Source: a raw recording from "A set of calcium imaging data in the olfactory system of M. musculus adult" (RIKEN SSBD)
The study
The authors use in vivo two-photon GCaMP imaging in adult mice to record sensory neurons, their axon terminals in glomeruli, and mitral/tufted cells, comparing activity during nasal airflow and during odors.

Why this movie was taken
It is one of a series on one field (posterior4) filmed at airflow rates of 50, 100, 200 and 300 (probably mL/min) in repeated trials, allowing comparison across rates and repeats. This is rate 200, trial 3. GCaMP (variant not recorded) reports calcium in mitral/tufted cell dendrites in glomeruli. Both panels show the same 509 x 509 µm field, 1.99 µm per pixel. Left: fluorescence in gray, fixed contrast, lightly smoothed. Right: dF/F against the 0-9 s mean, 4 µm blur: black no change, red +30%, yellow +80%, white +150% or more, blue -25%, cyan -50%. There are 104 frames, 0.429 s apart, each a 3-frame running mean, from 0.0 to 44.2 s of a 45 s recording. Stimulus times were not recorded; onset near 13 s is only inferred from other sampled trials, and the offset is unknown. No motion or bleaching correction; detector offset not subtracted. Sniffs cannot be resolved, and flicker or banding may be aliasing.

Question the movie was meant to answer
Does calcium in mitral/tufted cell dendrites change during nasal airflow without a stated odor, and if so where, when and in which direction?

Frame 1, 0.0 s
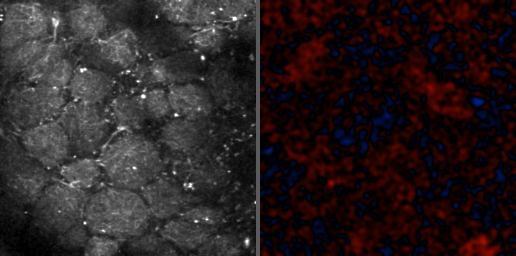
This is the glomerular layer of the olfactory bulb in a living mouse, where each rounded territory is a glomerulus packed with the apical dendritic tufts of mitral and tufted cells. In the mouse, sensory neurons expressing the same odorant receptor converge on a glomerulus and release glutamate onto these tufts. Periglomerular and short-axon cells inhibit tufts and sensory terminals within and between glomeruli, so input can raise or lower tuft calcium. GCaMP shows roughly two dozen tufts as fine, feltlike neuropil divided by dark seams, which probably hold unlabelled juxtaglomerular cell bodies; a few brighter processes in the seams are probably dendrites or other labelled neurites.

Many sensory neurons respond to mechanical pressure as well as odorants, as other work shows, so airflow alone could drive these tufts. The experiment asks which glomeruli respond, and with which sign.

The network is now at rest, before the inferred airflow onset. Calcium lies close to the baseline mean nearly everywhere, with small rises and dips mixed at a grain finer than a glomerulus, mostly noise. A few glomerulus-sized patches are slightly raised, possibly from spontaneous or breathing-linked activity, but one frame cannot separate that from slow baseline drift.

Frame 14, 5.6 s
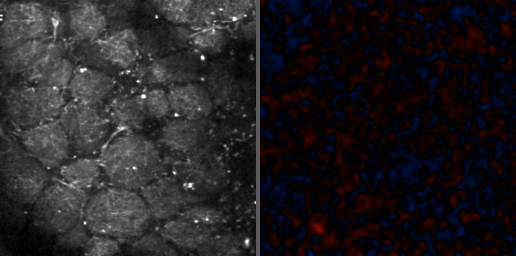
The mitral/tufted network stays in its resting state, with small fluctuations and no lasting response. The raised patches of the first frame fade as part of a field-wide fall, from about 2% above the baseline mean to 2% below it within about 2 s, and calcium signal returns close to the mean by 5.6 s. Repeat trials of this field open with a similar fall of a few percent, so it probably reflects settling at the start of each recording more than activity. Breathing-linked input shared by many glomeruli could add to it, but breathing cannot be resolved here.

A few changes do respect glomerular borders. One small glomerulus rises by about 5% as a unit at 2.6 s while its neighbours are flat or lower, and is back near baseline by 3.9 s. A patch near the upper left, raised at the start, rises faintly again at 4.7 s. Mitral and tufted cells of one glomerulus share input and are electrically coupled, so these are probably brief spontaneous activity, though barely above noise. An airflow response would have to be stronger or longer-lasting than this.

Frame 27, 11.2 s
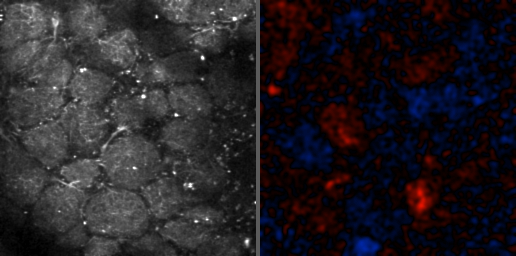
Individual glomeruli now change calcium as units and in opposite directions, before the inferred onset near 13 s. The fibrous glomerulus in the upper middle rises by about 12% at 7.3 s and has faded by 8.6 s, so it looks like a spontaneous burst shared by its coupled mitral and tufted tufts. From 9.4 s the pattern lasts longer: one glomerulus right of the large lower one stays raised by roughly 10% on average, with parts near 25%. In another, left of centre, a V-shaped streak at its lower edge stands out first, from about 6.4 s, and by 10.3-11.2 s a weak rise of about 5% covers most of the tuft, perhaps one dendrite's activity joined by its partners'.

Neighbouring glomeruli dip by about 5-10% over the same seconds, consistent with lateral inhibition by periglomerular or short-axon cells, or with lost sensory drive. Repeat trials of this field do not reproduce the timing of this episode, which favours spontaneous activity over airflow that began early. The tissue does not move sideways measurably here, though a small focus change cannot be excluded, and slow drift would show more readily after the 9 s baseline window ends.

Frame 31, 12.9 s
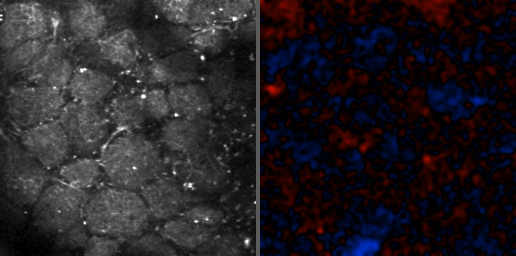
The early episode is ending: the two glomeruli that had risen together fall back within about 1.5 s, so their calcium is cleared as mitral/tufted activity subsides. The one right of the large lower glomerulus fades steadily and is near baseline by 12.9 s. In the one left of centre, most of the tuft falls first while the V-shaped streak outlasts it, which fits that streak being one or a few more active dendrites. Rises lasting only 3-4 s look more like spontaneous bursts than a sustained airflow response, though adaptation could also end them.

Activity meanwhile moves elsewhere. The upper-left corner glomerulus peaks near 12.0 s at about 10% and then weakens. The thick process at the central glomerulus's edge brightens from 11.6 s while that tuft dips by about 3% until 12.4 s; this may be dendritic calcium, or a slight focus shift. A small glomerulus at the bottom edge stays suppressed by about 10-13%, probably through inhibition or lost input, although drift could contribute. No network-wide airflow response has appeared.

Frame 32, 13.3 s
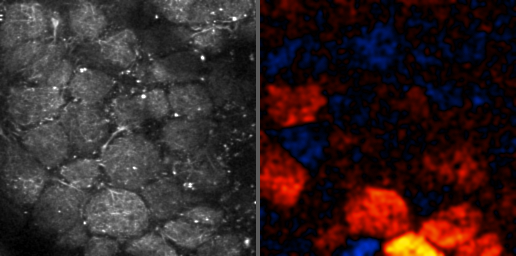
A selected set of glomeruli has now switched on together, the first response here strong and synchronous enough to suggest airflow-driven input. Within one 0.43 s step, two left-edge tufts, the large lower tuft and a cluster at the lower right rise by roughly 15-35%, and the bottom-edge tuft between the last two reaches about 70%. Each value is a three-frame mean that only the newest frame has raised, so the real jumps are larger. Calcium fills each tuft and stops at its border, as expected if sensory axons excite the coupled mitral and tufted dendrites of that glomerulus. A focus shift would not select glomeruli this way.

The same tufts switch on at the same moment in repeat trials of this field, including lower and higher flow rates, so a timed stimulus is far likelier than chance bursts. Most other tufts, including the large central one, stay near baseline, so the drive is selective: probably receptor types that differ in mechanosensitivity, as reported in sensory axons (PMC13116878), though trace odor in the air is possible. The glomerulus wedged between the two active left-edge ones dips by about 5%, consistent with lateral inhibition, but it and the small bottom-edge glomerulus were already low; the upper-middle tuft dips weakly at this frame.

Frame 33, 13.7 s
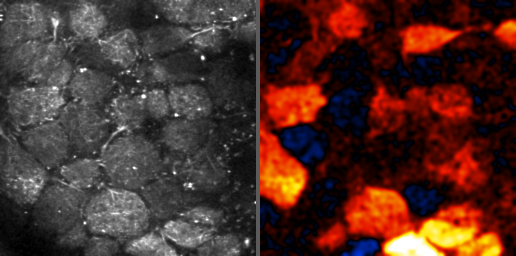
A second group of glomeruli joins the airflow-like response, while the first group shows that some inputs are already brief. The bottom-edge tuft climbs from about 70% toward the 150% display limit, and its lower-right neighbours and the lower left-edge tuft also strengthen. The large lower tuft gains only from 26% to about 40%; with three-frame averaging, so small a gain means its newest calcium sample is already lower, so its drive was a short pulse.

A wedge-shaped glomerulus near the upper right, at baseline before, reaches about 40% with its right-edge partner, followed by a round top tuft, a round one right of centre and weaker central tufts. Those at the top may lag partly because the scan had passed them before the stimulus took hold. The tufts right of centre share scan lines with the early upper left-edge tuft yet start later, so receptor types or local circuits probably differ in latency or threshold too. A thin process leaving the wedge's tip brightens as well, probably a dendrite sharing its calcium rise.

Suppression changes little: the left-edge tuft between active ones stays near -5%, and the one beside the large lower tuft, raised earlier, starts to dip. The fibrous upper-middle tuft turns to a slight rise.

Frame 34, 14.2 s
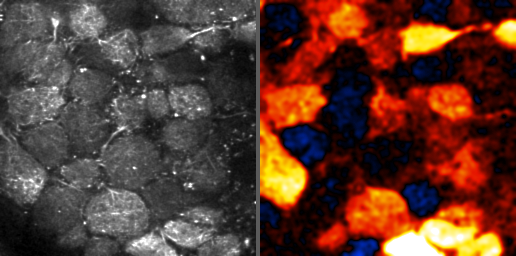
The response is separating by glomerulus into pulses and sustained drive. The large lower tuft, among the first to switch on, gains only from about 40% to 44%, so with the three-frame averaging its mitral/tufted calcium must already be falling. The wedge instead goes from about 40% to 90%, with its right-edge partner level with it, and the lower left-edge tuft reaches nearly 80%. Steps this even are what averaging makes of an abrupt onset near full strength, so these tufts were probably driven hard from the start and are holding their calcium, not building slowly. Later onset therefore does not mean weaker drive; receptor input, local inhibition and GCaMP kinetics probably set each tuft's time course. The bottom-edge tuft is beyond the display range, so its further rise cannot be judged.

Weaker tufts rise further in the upper left, and the fibrous upper-middle tuft reaches about 20%. A thin process at the right lights up, probably a dendrite or axon becoming active.

Suppression begins in the two tufts left of centre, between active neighbours, but is only about 2%. This fits inhibition recruited by growing excitation, lowering ongoing calcium, though lost sensory drive remains possible.

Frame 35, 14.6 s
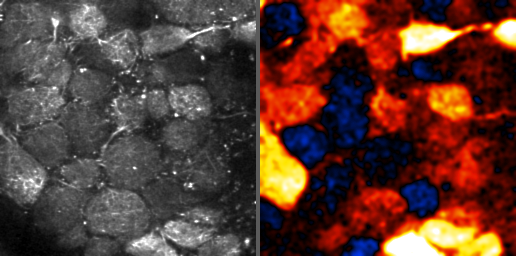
The mitral/tufted response is splitting into brief and sustained components: the large lower glomerulus drops from about 44% to 19% in one step, and the upper left-edge tuft, also among the first to switch on, weakens from 46% to 36%. The wedge and its right-edge partner meanwhile reach about 125-140%, and the round tuft right of centre nearly 60%; these last gains mainly complete a step smoothed by three-frame averaging. Because the bottom-edge and lower left-edge tufts started early yet stay high, early onset alone does not predict a short response. Receptor adaptation, presynaptic inhibition of sensory axons or inhibition of the tufts themselves could each cut off the drive; unresolved breathing modulation could contribute.

Suppression deepens gradually: the tuft beside the large lower one reaches about -9%, the left-edge one between active tufts about -9%, and the lower of the two left of centre -5%. The large central tuft and the small glomerulus above the lower-left one only begin to dip, by 1-2%. So gradual a fall is what GCaMP would show if ongoing firing had simply been cut, and the dips are confined to single glomeruli, which fits lateral inhibition, though lost sensory drive remains possible.

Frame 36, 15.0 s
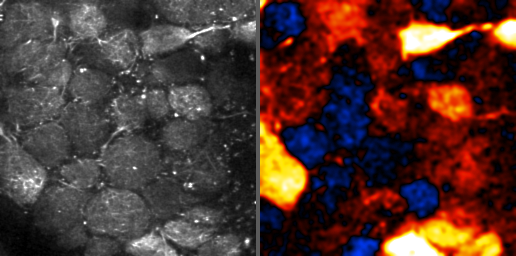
The mitral/tufted response is narrowing to its most strongly driven glomeruli. Moderately active tufts lose much of their calcium together: the upper left-edge tuft drops from about 36% to 14%, its upper-left neighbours and the fibrous upper-middle tuft roughly halve, and the large lower one falls to about 10%. The round top tuft, recruited late, also falls from 62% to 37%, so late recruitment does not guarantee a lasting response. The lower-right cluster is turning over too, losing roughly a quarter to a third of its rise. The wedge and its right-edge partner stay near 125-140%, and the lower left-edge tuft declines only slightly. A fall this fast suggests that excitatory drive dropped sharply, leaving GCaMP to decay. In the fading left-edge and central tufts, a few thin strands outlast the surrounding neuropil, perhaps individual dendrites that are still active.

Suppression does not lift as these neighbours quiet; it deepens slightly in the tufts left of centre and beside the large lower one, and is only about -2% in the large central tuft. Persistent lateral inhibition, sustained by the strongest glomeruli, could both hold these dips and trim weaker responses, though receptor adaptation or a shared breathing-linked trough could also explain the decline.

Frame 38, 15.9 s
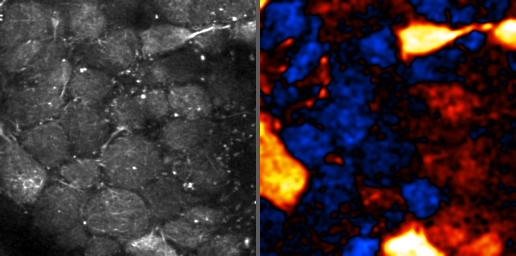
The mitral/tufted population is moving from fading excitation to widespread suppression, with strong calcium kept in only a few glomeruli. The fibrous upper-middle tuft and an elongated upper-left one, both mildly raised at 15.0 s, pass through baseline to about -10% by 15.9 s, joining the central dips. GCaMP decay alone would end at baseline, so this undershoot suggests that ongoing activity fell too, through lateral or feedback inhibition, lost sensory drive or after-hyperpolarisation. The same undershoot recurs in repeat trials, so a chance breathing trough is unlikely, though a small stimulus-linked focus change could add to it.

The lower-right cluster keeps falling, from about 80% to 25-40%, and the round tuft right of centre loses nearly two thirds of its rise. The lower left-edge tuft declines more slowly, to about 65%, while the wedge, its right-edge partner and the bottom-edge tuft stay very high, so their receptor input probably persists.

Thin strands along the upper-left tufts' borders stay raised as the neuropil dips, supporting separately active neurites, although small focus changes would affect such fine processes most.

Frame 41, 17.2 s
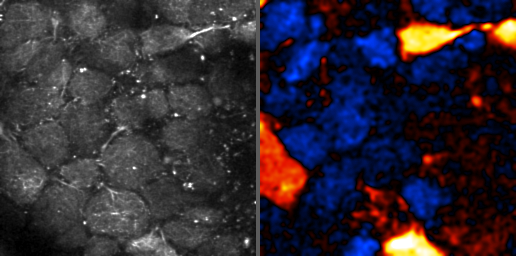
The mitral/tufted population is losing most of its remaining excitation while suppression holds, so drive is now concentrated in the wedge, its right-edge partner and the bottom-edge tuft. The round tuft right of centre and the lower-right cluster decay to near baseline. The lower left-edge tuft falls from about 65% to 34%, while the wedge slips less steeply, to roughly 95%. Such unequal decay under the same airflow suggests that receptor adaptation or local inhibition differs between glomeruli. The dips deepen by only a few percent, the deepest reaching about -20%, so inhibition or lost drive is approaching a plateau.

Small structures run against this decline. Two compact, cell-body-sized spots on the right brighten steadily to about 50%, one with a short process, perhaps external tufted or other juxtaglomerular neurons. Branching strands also sharpen in the large lower tuft while the upper-left strands fade. Similar spot brightening recurs at this time in repeat trials, so it follows the stimulus. Late calcium activity could explain it, but the tissue also begins to shift sideways by a few tenths of a micrometre during these seconds, so movement may contribute to the fine strands.

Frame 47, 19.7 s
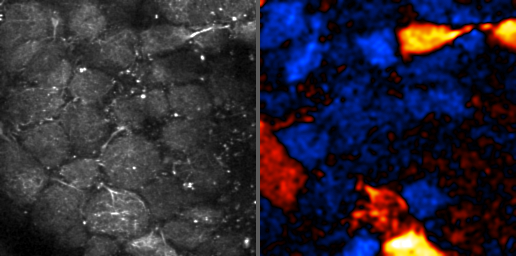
The mitral/tufted population is settling into a slow late phase in which most driven tufts lose calcium gradually, while one glomerulus regains it. The lower left-edge tuft slips from about 34% to 18% and the wedge and its right-edge partner decline to roughly 70%. The bottom-edge tuft falls to about 95% by 18.4 s and then recovers past 105%. Such slow, uneven decay suggests receptor input persists and adapts rather than stopping.

The large lower glomerulus, one of the first to respond and quickest to fade, rises again from about 18.9 s to 17% at 19.7 s, close in time to the bottom-edge tuft's recovery, along a strand entering at its top and branching inside. Both waves recur at nearly the same time in repeat trials at this rate, so they follow the stimulus rather than chance bursting; slow modulation of the drive or aliased pulses are possible. The pattern fits the apical tufts of one or a few re-excited cells. A sideways tissue shift of about 0.4 µm sharpening these branches cannot be ruled out, but it has already levelled off.

The two compact spots fade by 19.7 s; rising then falling fits transient cell activity better than a lasting shift. Suppression also redistributes: a tuft right of centre reaches about -11% as the dip left of centre weakens slightly, so inhibition or lost drive still varies locally.

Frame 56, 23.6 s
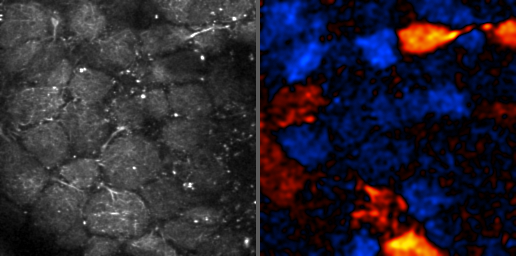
Mitral/tufted cells in a second glomerulus are re-exciting while the strongest responders keep losing calcium. The upper left-edge tuft, which like the large lower one switched on first and faded fast, climbs from baseline after 20 s and fluctuates around 10% from 21.0 s, with its strands near 25%. Its lower border strand was already raised before the interior filled patchily, which fits a few dendrites leading their coupled partners. The large lower tuft falls back by 21.4 s, rises again to about 24% at 22.7 s and then halves, and the bottom-edge tuft peaks with it at about 90%. These waves recur in repeat trials at the same rate, so they are probably paced by the stimulus, with inhibition or adaptation curtailing drive between them, rather than spontaneous; aliasing of faster pulses is possible.

The wedge and its right-edge partner slide to roughly 55% and 40%, and the lower left-edge tuft to about 10%. This decline fits adapting input until 23.2-23.6 s, when the bottom-edge tuft drops from about 80% to 55%, a break steeper than its earlier decay that may mark the airflow ending. The suppressed glomerulus between the left-edge tufts barely changes as its upper neighbour reactivates, so its dip does not simply track that neighbour's activity.

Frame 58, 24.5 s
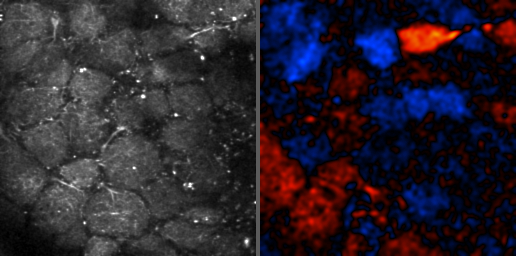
The mitral/tufted network is switching state abruptly: driven tufts collapse while quiet or suppressed neighbours become active. The bottom-edge tuft falls from about 55% to 9% within 0.9 s and the wedge's right-edge partner from about 40% to 18%, while the upper left-edge and large lower tufts lose their late activity. The wedge only slips to about 40%, so the two tufts that rose together now part. This break looks like lost drive, and it comes at the same moment in repeat trials and at other flow rates, so airflow very probably ended near 23.5-24 s.

The tuft left of the large lower one and the small glomerulus above it rise together to about 12%, the lower left-edge tuft strengthens slightly, and two tufts left of centre rise to 5-9%. The small tuft beside the collapsing bottom-edge one turns from about -15% to +5%, which fits release from lateral inhibition; rebound firing or a separate "off" input is also possible. Dips elsewhere persist, so release is local.

In the large lower tuft, strands remain bright beside dark edges as the neuropil fades, so the sideways offset of about 0.4 µm acquired earlier may shape part of this pattern. That offset does not change here, so sideways movement does not explain the switch itself.

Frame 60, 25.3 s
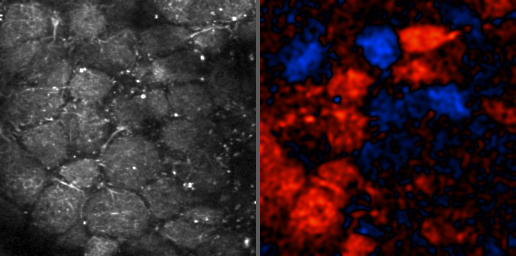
The mitral/tufted network is moving further into its late state: tufts that airflow had barely driven or had suppressed are gaining calcium, while the wedge decays to roughly 30% and its right-edge partner nears baseline. Two tufts left of centre climb steadily to about 25% and 16%, the one left of the large lower glomerulus reaches about 26%, and the glomerulus just below the wedge about 20%. Calcium fills these tufts broadly rather than only along strands, so coupled cells are probably active together.

Suppression lifts to near baseline in the left-edge tuft between its neighbours, the upper-left corner and the tuft right of the large lower one, so release is now broader. The small tuft beside the former strongest responder climbs to about 20%, while that bottom-edge tuft itself stays at baseline, showing that its strong drive has gone. The same group rises at this time in repeat trials, so it is a response to airflow ending: disinhibition, rebound or a separate "off" input. Offset responses to odors are known in juxtaglomerular neurons (PMC3578271). The elongated upper-left tuft stays near -12%, the fibrous upper-middle one near -17% and one right of centre near -13%, arguing against a uniform drift.

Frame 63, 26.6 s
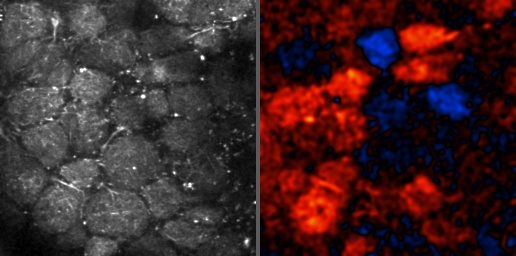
The mitral/tufted network is extending its off-phase activity to glomeruli that had recently gone quiet. The upper left-edge tuft, which collapsed near 24.5 s, rises again: strands and a bright spot at its borders were active first, then calcium fills the interior by 26.2 s, at roughly 20-25% on average. This is its third rise, and a rise here recurs in repeat trials at this rate, so it looks like a delayed response to airflow ending rather than a chance burst; rebound or released inhibition could drive it. The tuft right of the large lower one also climbs, from about 4% to 18%, after being suppressed throughout the airflow response, and does so in repeats too, which again fits release. The two tufts left of centre and the one left of the large lower glomerulus gain or hold, at roughly 15-35%.

The elongated upper-left tuft recovers from about -12% to -3%, and the one between the left-edge tufts rises to about 8% alongside its reactivating neighbour, so these two are not simply opposed. The lower left-edge tuft meanwhile fades, while the wedge holds near 35%. The fibrous upper-middle tuft stays near -16% and one right of centre near -13%, so recovery from inhibition or lost drive still differs between glomeruli.

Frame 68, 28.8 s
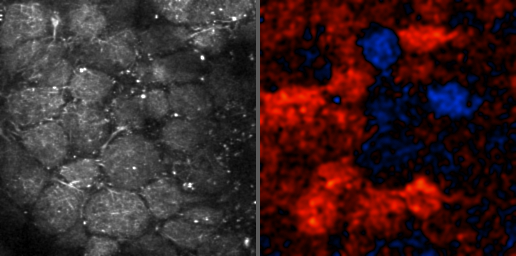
The mitral/tufted network is letting go of its remaining airflow-driven calcium while late activity moves among neighbouring glomeruli. The wedge slips from roughly 36% to 27% and the lower left-edge tuft fades to about 8%, while the bottom-edge tuft, once the strongest responder, stays at baseline. The wedge's slow, graded loss, so unlike the bottom-edge tuft's abrupt one, shows that glomeruli lose drive or clear calcium at different rates. The small tuft beside the bottom-edge one loses most of its off-phase rise, from about 16% to 7%.

The large lower tuft instead climbs from about 5% to 15%, its interior filling toward its right neighbour, which strengthens to about 24%, while the tuft to its left weakens from 30% to 23%. Broad filling suggests coupled cells active together. Between the lower-left glomeruli, one bright neurite dims relative to another that crosses it; the tissue stays in place sideways, so this is probably activity passing between two separate processes, though a focus change is possible.

The tuft below the wedge loses most of its rise, but the upper left-edge tuft holds near 25%. Suppression in the upper-left tuft lifts to baseline and in the fibrous upper-middle tuft eases to about -12%, while one right of centre stays near -13%, so their inhibition or lost drive outlasts much of the excitation.

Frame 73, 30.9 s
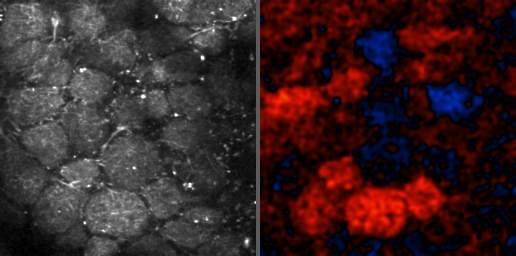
The mitral/tufted cells of the large lower glomerulus are now strongly co-active, while most other raised tufts lose calcium. Calcium in this glomerulus climbs steadily from about 15% to 25%, filling the tuft evenly up to its border. That fits shared input and electrical coupling recruiting most of its cells, and makes a focus shift sharpening a few strands a poor explanation for this rise. Repeat trials at this rate show the same climb in the same seconds, so it is a late consequence of the airflow episode, perhaps slow rebound or recovery from inhibition, rather than a spontaneous burst.

The tuft to its left falls from about 23% to 16% over the same 2 s, which could reflect lateral inhibition. Yet its right neighbour and the small glomerulus above the fading tuft hold near 20%, and in a repeat trial where the left tuft stays at baseline the large tuft still climbs, so its rise does not depend on that neighbour. The wedge, a strong onset responder, keeps fading to about 16%; renewed airflow drive would probably have raised it too.

The fibrous upper-middle tuft has recovered slightly to about -9% and the one right of centre stays near -11%, so their inhibition or lost drive is easing slowly.

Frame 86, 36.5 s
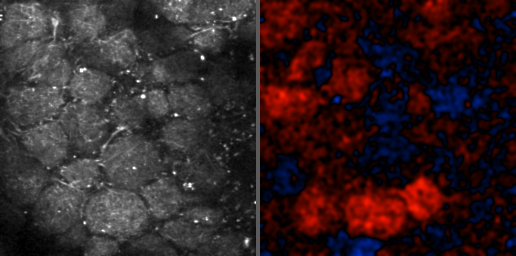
Mitral/tufted activity is passing its late peak while most onset responders lie near baseline. The large lower glomerulus reaches about 31% near 33.5 s and slips to roughly 19%. Its right neighbour climbs alongside it but peaks slightly later, at about 35%, and holds a little more calcium, so the two may share drive without being locked together. The small glomerulus above the left neighbour weakens, rebounds to about 20% at 33.5 s and then fades, leaving streaks at 34.8-35.6 s; the tissue does not move sideways then, so these may be a few neurites outlasting the rest, though a focus change is possible.

The bottom-edge tuft, driven hardest at onset, stays at baseline, and the lower left-edge one dips only weakly, by about 2-4%, whereas the wedge is still fading near 8%. The small tuft beside the bottom-edge one, active after airflow ended, sinks to about -9%. This new dip fits feedback inhibition or reduced spontaneous input, although drift could contribute this late.

Meanwhile the fibrous upper-middle tuft recovers to about -2%, the tuft right of centre to about -7%, and the once-suppressed elongated upper-left tuft holds near 10-14%. Suppression is therefore still lifting in most glomeruli, with a fresh dip in one.

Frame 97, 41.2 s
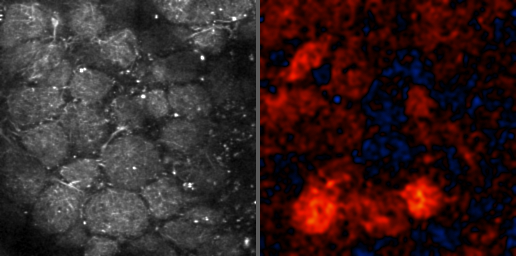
Activity among the lower glomeruli is changing hands: the mitral/tufted tuft of the large lower one loses calcium, falling from about 19% to 14%, while the tufts on either side gain it. The left neighbour climbs steadily from about 14% to 30%. The right one dips to 17% near 38.2 s, then rises from 39 s to a similar 30%. The left tuft had faded as the large one rose near 30 s, so within this trial the two look opposed, as mutual inhibition would predict. Repeat trials argue against it: there the large tuft declines over these seconds even when its left neighbour hardly rises, and the right neighbour previously rose with the large tuft. Independent slow activity is the simpler reading. Both flanking tufts fill broadly, as coupled cells would, and the process crossing at the left one's border brightens without any sideways tissue movement.

The small tuft beside the bottom-edge one recovers from about -12% to baseline, making bleaching a poor explanation for its dip and favouring transient inhibition or reduced drive. The central tuft's dip, only 1-2%, persists. With no synchronous multi-glomerular onset, this looks like ongoing local activity rather than renewed airflow drive.

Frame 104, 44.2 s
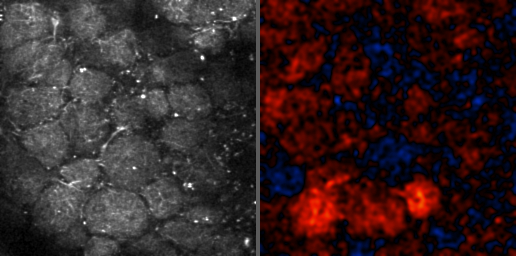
The mitral/tufted network ends the recording in slow, local activity. The two tufts flanking the large lower glomerulus slip only slightly, from about 30% to 25%, while the large one stays near 14% and fills more evenly. With no further exchange between them, nothing new supports mutual inhibition.

Elsewhere calcium wanes: the elongated upper-left tuft fades from about 15% to 11%, and the small round one right of centre drops from about 15% to 6% by 42.5-42.9 s before partly recovering. The fibrous upper-middle tuft rises briefly to about 7% at 41.6 s and falls back to about -5%, and the lower left-edge one ends near -3%. Such small dips, in tufts that had just been at or above baseline, suggest fluctuating inhibition or drive rather than bleaching, but they are close to noise.

No second synchronous onset appears. Selective excitation near 13.3 s, with suppression in other glomeruli and a reversal near 24 s, is therefore the best candidate airflow response. The same onset and reversal recur in repeat trials of this field at several flow rates, which ties them to the stimulus protocol; without recorded stimulus times or an odor-free control, a trace odor in the air cannot be excluded.

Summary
Each glomerulus holds the apical tufts of coupled mitral and tufted cells, which receptor axons excite and local interneurons restrain. Until about 13 s, tuft calcium stayed near baseline apart from brief, single-glomerulus fluctuations, probably spontaneous. At 13.3 s a selected set switched on together; at 13.7 s more joined, and the strongest reached about 140% or more by 14.6 s. Onsets were abrupt, and the apparent build-up is largely three-frame averaging. Moderate responses faded within about 2 s. By 17.2 s strong calcium remained mainly in the wedge, its right-edge partner, the bottom-edge tuft and, more weakly, the lower left-edge tuft, amid widespread suppression of roughly 5-20%. Receptor adaptation and lateral inhibition could together produce this narrowing. From 17 to 23 s a few tufts showed slow waves of renewed activity. At 23.6-24.5 s the bottom-edge and right-edge tufts collapsed, and several quiet or suppressed tufts then rose, probably because airflow had ended. Afterwards activity moved slowly among glomeruli. It ended at 44.2 s with modest rises in the lower tufts and most early responders near baseline.

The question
The movie largely answers the question. Mitral/tufted tuft calcium changes without a stated odor, in both directions and glomerulus by glomerulus. Increases appear at 13.3-13.7 s in left-edge, lower, lower-right and upper-right glomeruli. Decreases grow gradually from 13.7 s beside active tufts and spread across central and upper-left glomeruli by 15.9-17.2 s. A second change at 23.6-26.6 s ends some responses and starts others, almost certainly at airflow offset. Onset and offset patterns recur in the other trials examined at rates 50, 200 and 300, so they are tied to the stimulus protocol. Receptor-dependent airflow responses are known in sensory axons and mitral dendrites (PMC13116878). Trace odor remains possible, because stimulus times and a no-flow control are missing. The tissue moved sideways by only about 0.4 µm, mostly at 15-18 s, so movement does not explain the glomerular pattern, though fine strands are less certain and focus changes cannot be excluded.

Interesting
1. The wedge and bottom-edge tufts are nearly invisible at rest yet respond most. They may have low resting calcium and little spontaneous input. I am sure of the pattern but not its meaning: a dim baseline inflates dF/F, the unsubtracted detector offset compresses it, and expression may differ. Offset-corrected absolute changes and a structural reference label would test this.

2. The wedge and right-edge tuft rise and decay together during airflow, and a bright process runs between them, but they part at offset: the right-edge tuft is near baseline by about 25 s while the wedge fades over many seconds, in repeats too. Shared input alone would not predict this; different inhibition, late input or calcium clearance might. Connection is a guess. Volume imaging with single-cell filling, and odor tuning of both tufts, would test it.

3. Tufts left of centre, below the wedge and beside the large lower one were weak or suppressed during airflow but active after it, in repeats too, and the large lower tuft rebounds about 7-10 s after offset in repeats at this rate. This could be disinhibition, rebound or "off" input; I am sure the off-phase is real, not of its mechanism. Varying airflow duration, imaging sensory terminals and blocking GABA receptors locally could separate these.

